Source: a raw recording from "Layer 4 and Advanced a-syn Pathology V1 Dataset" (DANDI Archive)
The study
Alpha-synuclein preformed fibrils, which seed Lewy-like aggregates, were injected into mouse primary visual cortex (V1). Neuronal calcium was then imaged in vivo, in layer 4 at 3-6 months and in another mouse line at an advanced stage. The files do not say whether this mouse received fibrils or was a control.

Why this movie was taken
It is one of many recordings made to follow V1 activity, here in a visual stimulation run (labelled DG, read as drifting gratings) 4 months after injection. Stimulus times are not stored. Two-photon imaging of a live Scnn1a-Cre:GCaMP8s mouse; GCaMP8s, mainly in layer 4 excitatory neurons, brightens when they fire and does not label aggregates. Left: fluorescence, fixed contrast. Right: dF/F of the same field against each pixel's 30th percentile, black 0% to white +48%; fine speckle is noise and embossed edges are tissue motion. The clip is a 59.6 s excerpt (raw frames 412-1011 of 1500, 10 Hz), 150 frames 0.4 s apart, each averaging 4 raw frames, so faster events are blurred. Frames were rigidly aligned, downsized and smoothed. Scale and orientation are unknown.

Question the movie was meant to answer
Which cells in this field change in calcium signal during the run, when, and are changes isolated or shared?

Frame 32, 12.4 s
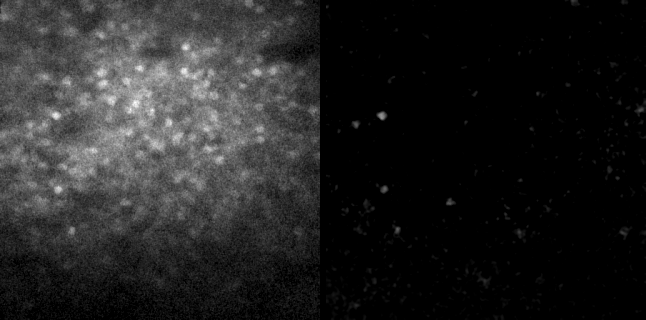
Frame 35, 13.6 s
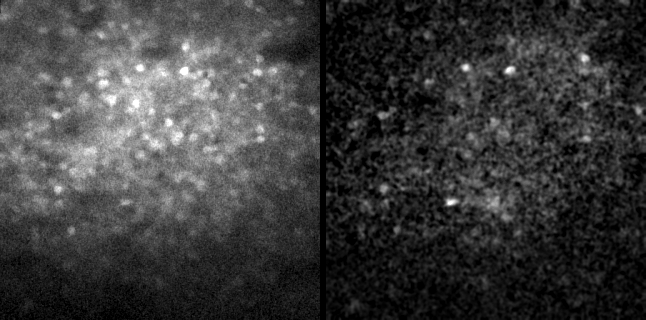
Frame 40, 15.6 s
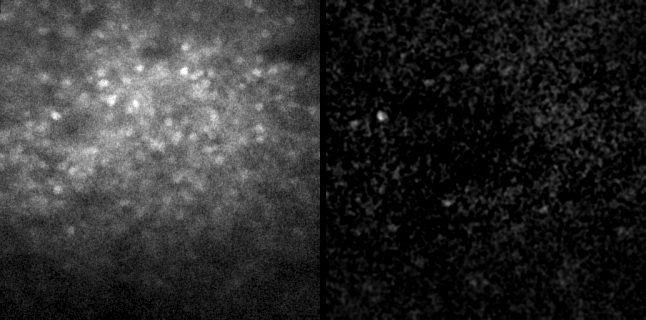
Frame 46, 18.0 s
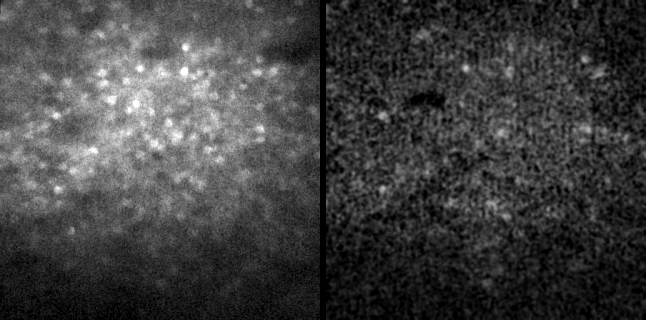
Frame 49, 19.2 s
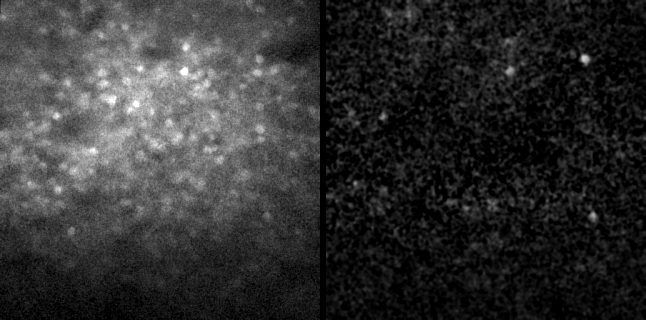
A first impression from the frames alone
The same upper-field ensemble appears to be recalled on three successive swells. The notes describe the joint onset at 13.6 s and later upper bursts one cell at a time. Across the contact sheets, what look like the same three positions stand out at 13.6 s, 18.4 s and 22.0 s, about 4 s apart. Two of them also stand out at 34.0-34.4 s. Recurrence of the same cells says more than a shared background rise: a paced input seems to pick the same subset each time. If the direction of the gratings changed between swells, recall of the same set would be unexpected for sharply tuned cells. It could mean repeated presentation of one direction, broad tuning, shared retinotopy, or a recurrently linked ensemble. Position matching is by eye, and these somata also have high resting contrast.

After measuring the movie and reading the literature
Three cells brighten on shared four-second swells
Three cells in a mouse's visual cortex look bright together on three swells about four seconds apart, but many other cells and the surrounding tissue rise on the same swells, and whether the three form a linked group could not be tested without the stimulus log.

The decisive tests, alignment to a stimulus log and a spontaneous run of the same field, cannot be made. What follows separates what is seen from that.

Seen: three somata in the upper field stand out at the same positions at 13.6, 18.4 and 22.0 s, one a ring with a dark centre. After subtraction of the local surround, two of the three rise on all three swells. The third, beside the dark gap, does not follow each swell: it stays bright through the second and third and peaks between them. An earlier apparent failure of the ring cell was my mask lying on its dark centre.

The trio is not an exclusive subset. At the same correction 21 of 198 cells rise on all three swells; with a weaker correction (0.7), nearer the published contamination values of about 0.6, 54 do. With division by the surround only 2 do and none of the trio does, though division may remove real responses.

The swells recur about every 4 s. Field-wide power at 0.25 Hz stands out in 5 of 5 stimulation movies and in 0 of 1 spontaneous movie. At the level of single cells it exceeds all other tested rhythms in 4 of 5. That this is the grating cycle is inferred. Four-frame averaging could alias a faster body rhythm here, but the same period in four mice makes that unlikely.

Against a purely common signal, the three traces correlate above random triples, also outside the seconds that drew the eye (0.39 after 25.2 s), and co-activity beats shifts by whole cycles when that episode is included. With drift, cycle and global signal removed, the residue over all outside data is 0.26 (1.9% of matched triples). It is uneven: 0.06 at 0-12 s, 0.23 at 25-42 s, carried by one pair, 0.26 at 42-60 s. The trio was chosen by eye and the tests are not corrected for that. Shared tuning or retinotopy would explain it; a linked ensemble is possible.

Adjacent cycles are no more alike in onset pattern than distant ones, so no repeated direction is identified, though for this triad alone it is not excluded.

The nearest paper opened reports grating-driven neuropil in mouse V1, coherent across the field, that inflates apparent cell correlations. Layer 4 cells are mostly responsive and broadly tuned, and recurring V1 ensembles are known. Nothing new is established. The record gives neither a paper nor this mouse's injection status. I put the common-signal account at about 65%.

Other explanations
1) Shared tuning or retinotopy, of the three or of B and C only: about 20%. For: B-C residual 0.71 at 25.2-42 s; trio residual 0.26 at 42-60 s. Against: 0.06 at 0-12 s; B-C 0.05 after 38 s. Decisive test (alignment to stimulus log) cannot be run.
2) Recurrently linked ensemble: about 7%. For: the residuals above. Against: C does not follow every swell; many other cells recur; selection by eye. Test in a spontaneous run of the same field cannot be run (the available one is another field or month).
3) One direction repeated over the three swells: about 5%. For: most three-in-a-row cells fall at this triad (21). Against: no extra similarity between adjacent cycles (centred lag-1 r -0.034; 0.03), though slow mean levels are alike in neighbours (0.46). Not excluded for this triad.
4) Artefact: about 3% for in-plane motion or display as the sole cause. Against: shifts <=0.5 px; A and B survive annulus subtraction. Stimulus-timed depth motion, or arousal as a non-artefact cause of the swell, is untested.

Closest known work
Nearest: PMC5519560 (passages opened): grating-driven neuropil in mouse V1, more reliable than cells, coherent over 200 um; contamination inflates cell-cell correlations from about 0.05 to 0.15-0.3. Same: field-wide driven signal making cells look co-active. Differs: layer 2/3, OGB/GCaMP6s, no synuclein.
PMC7092962 (passages opened): about 90% of mouse layer 4 cells respond to gratings, broad tuning (bandwidth 42.6 deg). Same layer; no ensembles tested in the passages read.
PMC4534383 (passages opened): shared gain and offset explain V1 co-fluctuation; electrophysiology.
PMC8376248 (passages opened): recurring V1 layer 2/3 ensembles, circular-shift tests; one orientation repeated 50 times.
PMC8643497 (only the opening seen in search, not opened): cortical dysfunction after synuclein seeding.
Left as new: nothing established; only an unexplained residual correlation in one trio of one movie.

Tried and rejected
Not run because impossible: stimulus alignment, all 1500 raw frames, same-field spontaneous comparison. Rejected: in-plane motion; uniform light leak, not favoured. Population correlation between swells (0.35/0.41/0.51) not relied on: neighbouring swells share trough frames; the same overlap affects a check contrasts. B masks on its dark centre superseded by a check. Mapping the trio to the other same-mouse run unreliable. p-values are uncorrected for eye selection and many tests.
PROCESSING: four-frame averaging (2.5 Hz) could alias a faster rhythm near 2.25 or 2.75 Hz (for example breathing) to 0.25 Hz, though the averaging would weaken it strongly (calculation); nearly equal periods in four mice and absence in the spontaneous run argue against it. The right panel uses a per-pixel baseline without surround subtraction, so any common rise makes responsive cells stand out together. The 60 s excerpt holds only about 15 cycles and cannot show a full direction sequence. Averaging cannot create three separate soma positions (inference).

